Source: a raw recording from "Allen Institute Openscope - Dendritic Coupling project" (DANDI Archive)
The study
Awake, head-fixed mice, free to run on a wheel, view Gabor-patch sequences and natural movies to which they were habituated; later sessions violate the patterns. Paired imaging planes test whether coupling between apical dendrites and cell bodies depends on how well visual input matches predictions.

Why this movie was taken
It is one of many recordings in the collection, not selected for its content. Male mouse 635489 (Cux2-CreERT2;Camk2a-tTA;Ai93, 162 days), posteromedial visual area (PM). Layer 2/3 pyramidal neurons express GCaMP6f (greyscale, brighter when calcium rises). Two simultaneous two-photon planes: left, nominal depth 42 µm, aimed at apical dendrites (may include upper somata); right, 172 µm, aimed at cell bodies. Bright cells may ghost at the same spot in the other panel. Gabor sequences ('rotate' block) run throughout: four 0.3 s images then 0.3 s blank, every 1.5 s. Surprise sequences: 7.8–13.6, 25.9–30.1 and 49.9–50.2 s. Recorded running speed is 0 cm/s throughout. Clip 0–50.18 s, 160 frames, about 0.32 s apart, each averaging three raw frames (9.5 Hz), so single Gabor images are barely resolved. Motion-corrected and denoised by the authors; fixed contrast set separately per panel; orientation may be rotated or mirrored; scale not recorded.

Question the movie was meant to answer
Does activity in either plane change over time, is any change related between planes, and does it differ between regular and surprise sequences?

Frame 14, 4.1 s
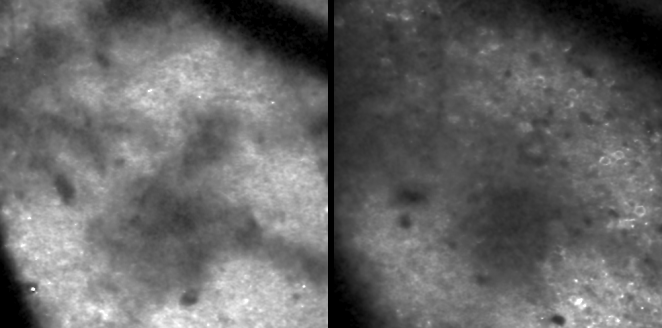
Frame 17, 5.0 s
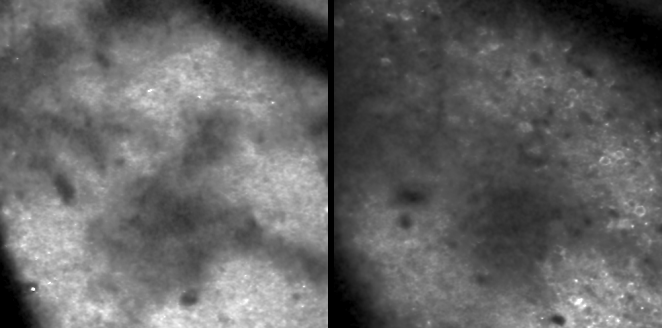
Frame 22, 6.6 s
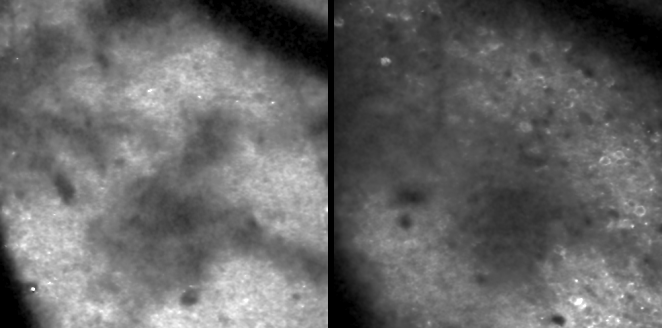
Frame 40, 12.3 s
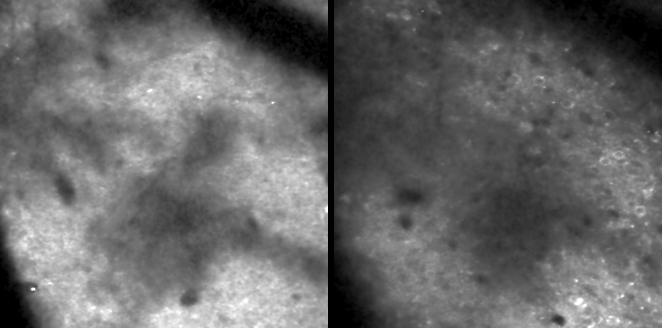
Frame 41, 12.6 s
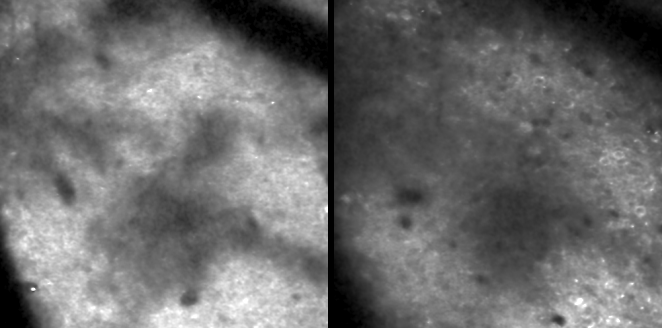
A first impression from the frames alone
A laterally offset deep profile and shallow punctum become active together four times, and the shallow side fades more slowly. Frames: both rise in the same frame at 4.1, 30.9, 37.9 and 47.3 s. At each clear event the punctum outlasts the deep profile; it is still raised at 32.8 s and 48.6-48.9 s. The offset rules out a same-position ghost. The 30.9 s event came while the diffuse signal was low, so a general population rise is not needed. Established: spikes can invade apical tufts, and tufts can generate local calcium events. Inference: these are probably two compartments of one layer 2/3 neuron with an oblique dendrite, or two cells with one reliable input. The slower shallow decay could mean slower clearance, indicator saturation or continued local input. This is the best candidate in the clip for the coupling the study looks for.

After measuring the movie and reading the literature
Branches of probably one neuron light up together
In one mouse, a spot near the brain surface and a thin fibre deeper down and well to one side brightened together in all ten clear fibre events across two recordings, probably because both belong to one nerve cell; the spot's longer glow is shared by round spots at the deeper level, so it is not special to the surface.

The test that would settle this, tracing the two processes to one cell, cannot be run on these data, and no parent soma is visible. What follows is functional evidence from one candidate neuron in one mouse.

The co-activity is real. A small shallow punctum and a thin deep profile, 66 pixels apart, are active together in 4 of 4 events, with onsets at 4.1, 30.9, 37.9 and 47.3 s, and neither shows an unpaired event. The deep side starts slightly earlier in two of them. Their correlation is 0.71 against a time-shifted maximum of 0.45, and the punctum is the best match to the deep trace anywhere in the shallow plane. The second best is the deep profile's own ghost at its own position, so optical bleed-through is recognisable and is not the explanation.

The pair recurs. In a recording two days earlier, after aligning the fields, 6 of 6 deep events are paired with the punctum, r = 0.80. There, the punctum's covariance map shows elongated deep processes running toward the right edge, round deep puncta and further shallow features, resembling pieces of one arbor. I put one neuron at about 80%. Against it stand one weak unpaired punctum event of seven, a slow punctum rise without the process, and amplitudes that do not match; two cells sharing a reliable input remain possible. A movie from 15 days earlier shows no such partner, but aligns poorly.

The longer shallow tail is present but partly misread. Display clipping inflates it; unclipped flank pixels keep the tail, though their half-decay times differ clearly in only one of four events. It is not unique to the surface: in the earlier recording, 5 of 5 deep puncta have an added decay of 0.3-0.7 s, 8 of 8 elongated deep sites 0-0.3 s, and 3 of 3 shallow sites 0.7-1.1 s. Shape is not a clean rule, since one shallow elongated feature is also slow, and these sites probably belong to one cell. The mechanism is untested. Averaging and denoising blur timing, but cannot create a specific link between planes.

Nothing is shown about surprise: 0 of 4 and 0 of 6 events fell in surprise sequences, expected by chance in 35% and 25% of shifts.

Such coupling is expected. Traced layer 2/3 dendrites show almost no activity independent of the soma (PMC6821494), and layer 5 visual neurons are strongly coupled across compartments (PMC6974354). The record poses the question without reporting this pair, and a related paper lacked same-cell recordings (PMC10860604). The use here is practical: a candidate same-neuron pair that can be found again, for testing in the full sessions.

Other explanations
1. Two or more cells with reliable shared input: about 17%. Against: 10 of 10 deep events paired over two days, sparse co-active processes. For: no tracing, unequal amplitudes, partly separate slow rises.
2. Same-position crosstalk ghost: under 1%; ghosts sit within a few pixels, the offset is 66 px.
3. Motion or focus shift: about 1%; correlation maps are near-empty elsewhere.
4. Chance: under 1%, given replication at coordinates fixed in advance by registration.
5. If one cell, the puncta may be dendrites cut in cross-section or axonal boutons; the data do not decide.
6. Clipping as the whole cause of the tail: rejected. Clipping inflates it.
7. Continued local shallow input: not required, because deep puncta share the tail; not excluded.
8. Denoising, 3-frame averaging, excerpting: averaging and denoising blur timing and could lengthen tails, but apply to both planes and cannot link one punctum to one process 66 px away in the other plane. The excerpt limits counts to 4 and 6 events and could miss unpaired events elsewhere in the session.

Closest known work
Nearest: PMC6821494 (opened; Kerlin 2019): GCaMP6f, layer 2/3 and layer 5 motor cortex, traced arbors. Same: dendritic transients mostly coincide with global events, and a decay constant is fitted for each dendrite or spine. Differs: anatomy known, different area, task. What is left as new: only this instance, in PM, at two depths, re-found two days apart, with anatomy unproven.
PMC6974354 (opened; Francioni 2019): layer 5 V1, planes 170 µm apart, highly correlated compartments; decay differs between compartments but is slower in the soma.
PMC10860604 (opened): same Cux2 line and Gabor-violation design, not the same neurons.
PMC10192216 (not opened, search hit): related multi-day dataset.

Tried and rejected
Rejected: same-position ghost, focus shift, general population rise, clipping as sole cause. All-pairs search in six movies: uninformative, null maxima up to 0.64-0.93. The ring-like soma at (278,221) in rec_15984200 is not an obvious parent: its largest event, about 48 s, is not shared, r = 0.16 with the punctum. The 'soma2' site there overlaps the active branch. A shallow-only slow decay was rejected by the deep puncta; a pure shape rule was not established. The blocky outline under the deep line is unexplained, probably processing or compression. Tests that could not be run: tracing or z-stack, the full session at 9.5 Hz, unclipped raw data.

